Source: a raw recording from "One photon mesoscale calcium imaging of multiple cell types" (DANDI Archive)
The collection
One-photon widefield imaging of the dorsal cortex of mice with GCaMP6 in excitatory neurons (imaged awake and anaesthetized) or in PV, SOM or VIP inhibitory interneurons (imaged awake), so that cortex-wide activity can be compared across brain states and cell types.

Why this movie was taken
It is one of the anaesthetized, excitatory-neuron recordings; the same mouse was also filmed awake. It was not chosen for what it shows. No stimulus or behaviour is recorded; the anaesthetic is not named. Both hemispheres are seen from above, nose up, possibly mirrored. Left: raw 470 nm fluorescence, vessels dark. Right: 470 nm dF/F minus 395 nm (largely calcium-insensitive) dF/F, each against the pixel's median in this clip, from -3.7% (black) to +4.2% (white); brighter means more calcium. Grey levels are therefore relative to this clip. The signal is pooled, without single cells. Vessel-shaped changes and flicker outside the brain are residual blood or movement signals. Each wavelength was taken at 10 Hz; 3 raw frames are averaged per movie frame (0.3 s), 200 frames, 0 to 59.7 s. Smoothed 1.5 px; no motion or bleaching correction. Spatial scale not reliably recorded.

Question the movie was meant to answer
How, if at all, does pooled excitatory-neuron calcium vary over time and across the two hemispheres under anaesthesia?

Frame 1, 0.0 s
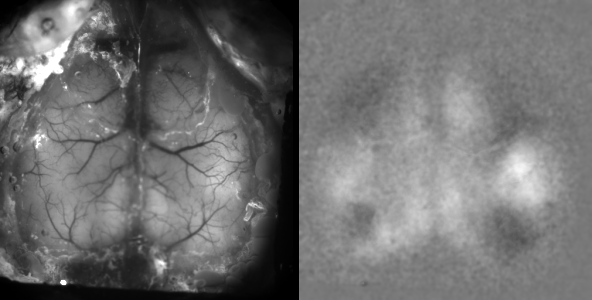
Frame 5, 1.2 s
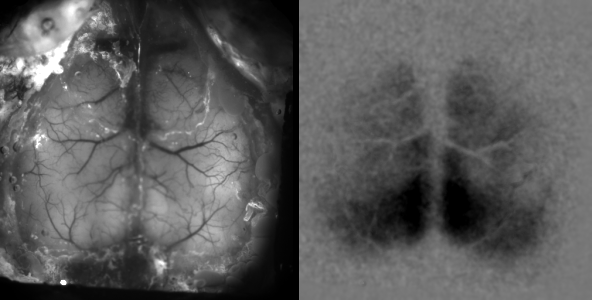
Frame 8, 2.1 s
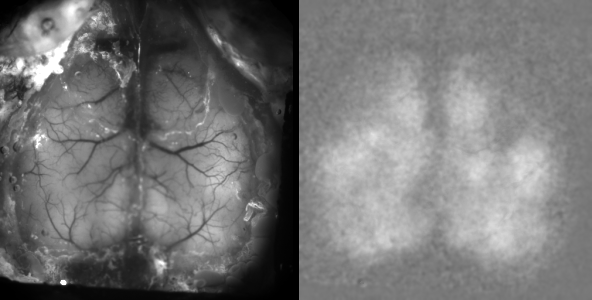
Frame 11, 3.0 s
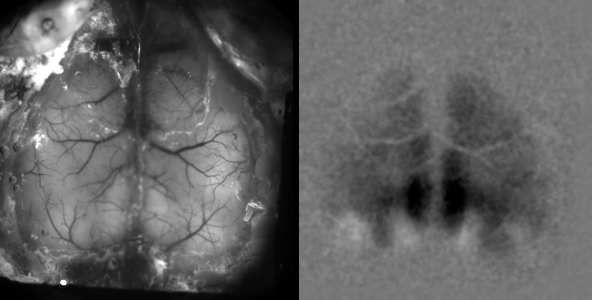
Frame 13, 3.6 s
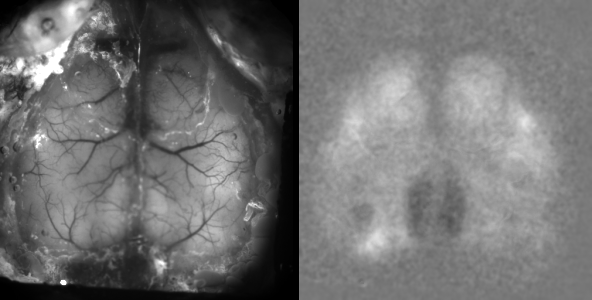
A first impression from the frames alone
Retrosplenial-like neurons seem to change from trough-dominated to burst-dominated dynamics across the minute. Seen: in the first third the strips stand out mainly as deep lows against less-low or active cortex (1.2-1.5, 3.0-3.3, 5.1, 6.6, 10.2, 11.7, 13.5, 18.6 s). From about 32 s they more often stand out as isolated highs over quiet or median cortex (32.4, 33.9, 45.9, 49.2-49.5, 54.3, 56.1, 57.9 s), although deep lows still occur (42.6, 44.7, 52.8, 59.7 s). The notes describe changing partners but not this slow change in the sign of the events. Inference: the local network may have moved from mostly active with brief Down states to mostly quiet with brief Up states, as could happen if anaesthetic depth drifted. Uncorrected bleaching would lower late values, so it does not easily explain more late highs. The sampled frames could exaggerate the trend.

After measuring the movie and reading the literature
Retrosplenial strips brighten; dips do not become bursts
In one anaesthetized mouse the paired midline strips at the back of the cortex became brighter relative to four other areas after about 15 seconds, but the shape of their fast up-and-down swings did not measurably change, so the claimed switch from dips to bursts was not found.

The test the claim needs, a change in event shape, came out against it. If retrosplenial cortex had gone from mostly active with brief Down states to mostly quiet with brief Up states, skewness should turn positive. After slow drift is removed it is -0.26 early and -0.31 late, alike in both hemispheres and at four shifted ROI positions. Fast lows and highs are equally common throughout. A strong planted switch was detected in 300 of 300 simulations; a weak one would be missed. A second necessary test, against an anaesthetic or breathing log and the adjoining clips, cannot be run.

What the reader saw is in the pixels: 22 of 22 listed frames have the stated sign. The strips' level goes from -1.0 % in the first 15 s to +1.0 % at 30-45 s, then +0.4 %; relative to four other areas it goes from -1.1 to +0.8 %. The shift is in both strips and in none of four control areas. Most occurs by about 18 s, but the relative level rises further and dips at 42-48 s, so neither a clean step nor a steady drift fits well.

The picture's processing helps make the impression. Zero is each pixel's median over this 60 s excerpt, so a low start and higher later level turn similar swings from lows into highs. The 1:1 reference subtraction adds to it: about two thirds of the relative shift is present in 470 nm alone, but there it is not significant (p=0.125), and the strip's own 470 nm level does not reliably change (p=0.87). Averaging to 0.3 s could hide brief asymmetric events; raw frames were not available. Motion and clipping are negligible.

The strips' coupling to the other areas also falls, 0.82 to 0.47 (free-split p=0.014), including in high-passed 470 nm. This is not a special signature: in SLC02 coupling rises by a similar amount, and three movies show no free-split change. The level shift has a nominal counterpart in 1 of 4 other movies, a third the size, and no movie of five shows a significant skew change.

Seen: a level shift and reduced coupling in one clip of one mouse. Untested: the cause. The nearest paper opened, PMC11116703, reports retrosplenial prominence that depends on anaesthetic depth; the probable source paper could not be read. I conclude that this is an ordinary regional baseline fluctuation, probably mixed with imperfect blood correction, not a switch from troughs to bursts.

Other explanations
(1) Residual haemodynamics or the 1:1 subtraction as main cause: scaling the 395 nm term from 0 to 1.2 moves the strip's shift from +0.41 to +1.60 % and the relative shift from +0.91 to +1.51 %, so the size depends on the processing but the sign does not. About 30 %. (2) Switch from mostly active with brief Down states to mostly quiet with brief Up states: needs skew to turn positive and time above mid-range to fall; neither does, and a strong planted switch would have been detected. A weak one is not excluded. About 5 %. (3) Drifting anaesthetic depth: needs an anaesthetic or breathing log, which does not exist here. The strip's spectral peak moves from 0.55-0.60 Hz to 0.1 Hz in the last third, and coupling falls in some other areas too, which would fit it; the absence of a relative level shift in 4 of 4 control areas does not argue for it. About 4 %. (4) Motion, bleaching or clipping: about 1 %.

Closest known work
Nearest, PMC11116703 (opened, passages read): widefield jRCaMP1b in three mice under stepped isoflurane; retrosplenial components are most prevalent in deep anaesthesia, and correlations fall toward wakefulness. Same: retrosplenial cortex stands out under anaesthesia and depends on state. Different: compares imposed depths, no within-minute level shift or event polarity in the passages read. PMC5648115 (opened, passages read): GCaMP6 widefield, awake and ketamine/xylazine; warns that short-window correlation variance can be sampling error, yet finds 30 s motor maps relatively stationary; no event-polarity measure seen. PMC9722264 (opened, passages read): bimodal slow-wave versus persistent states under isoflurane or medetomidine; states imposed. PMC7900541 (opened, passages read): Up and Down durations vary with anaesthetic level, electrophysiology. PMC7835516 (abstract only): burst suppression is locally asynchronous in rats. PMC10764905 (opened only for its reference list). Left as new: one example of a within-minute level shift limited to retrosplenial-like strips; no new kind of event.

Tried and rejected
Skew on raw and high-passed signals (two cut-offs), high/low counts, time above mid-range: no polarity change. Subtraction coefficients 0 to 1.2. Barrel (p=0.041) and hindlimb (p=0.003) first also gave relative shifts, but these came from having the strip in their reference: without it 0 of 4 control areas shift (p 0.25-0.56). The fixed-split level test (p=0.002) is post hoc, because the split came from the reader's description; I rely on the free split. My earlier description of the change as step-like was too strong. The 395 nm trace was derived as 470 nm minus the right panel, not measured directly. A check stopped on a formatting error; a check completes it.

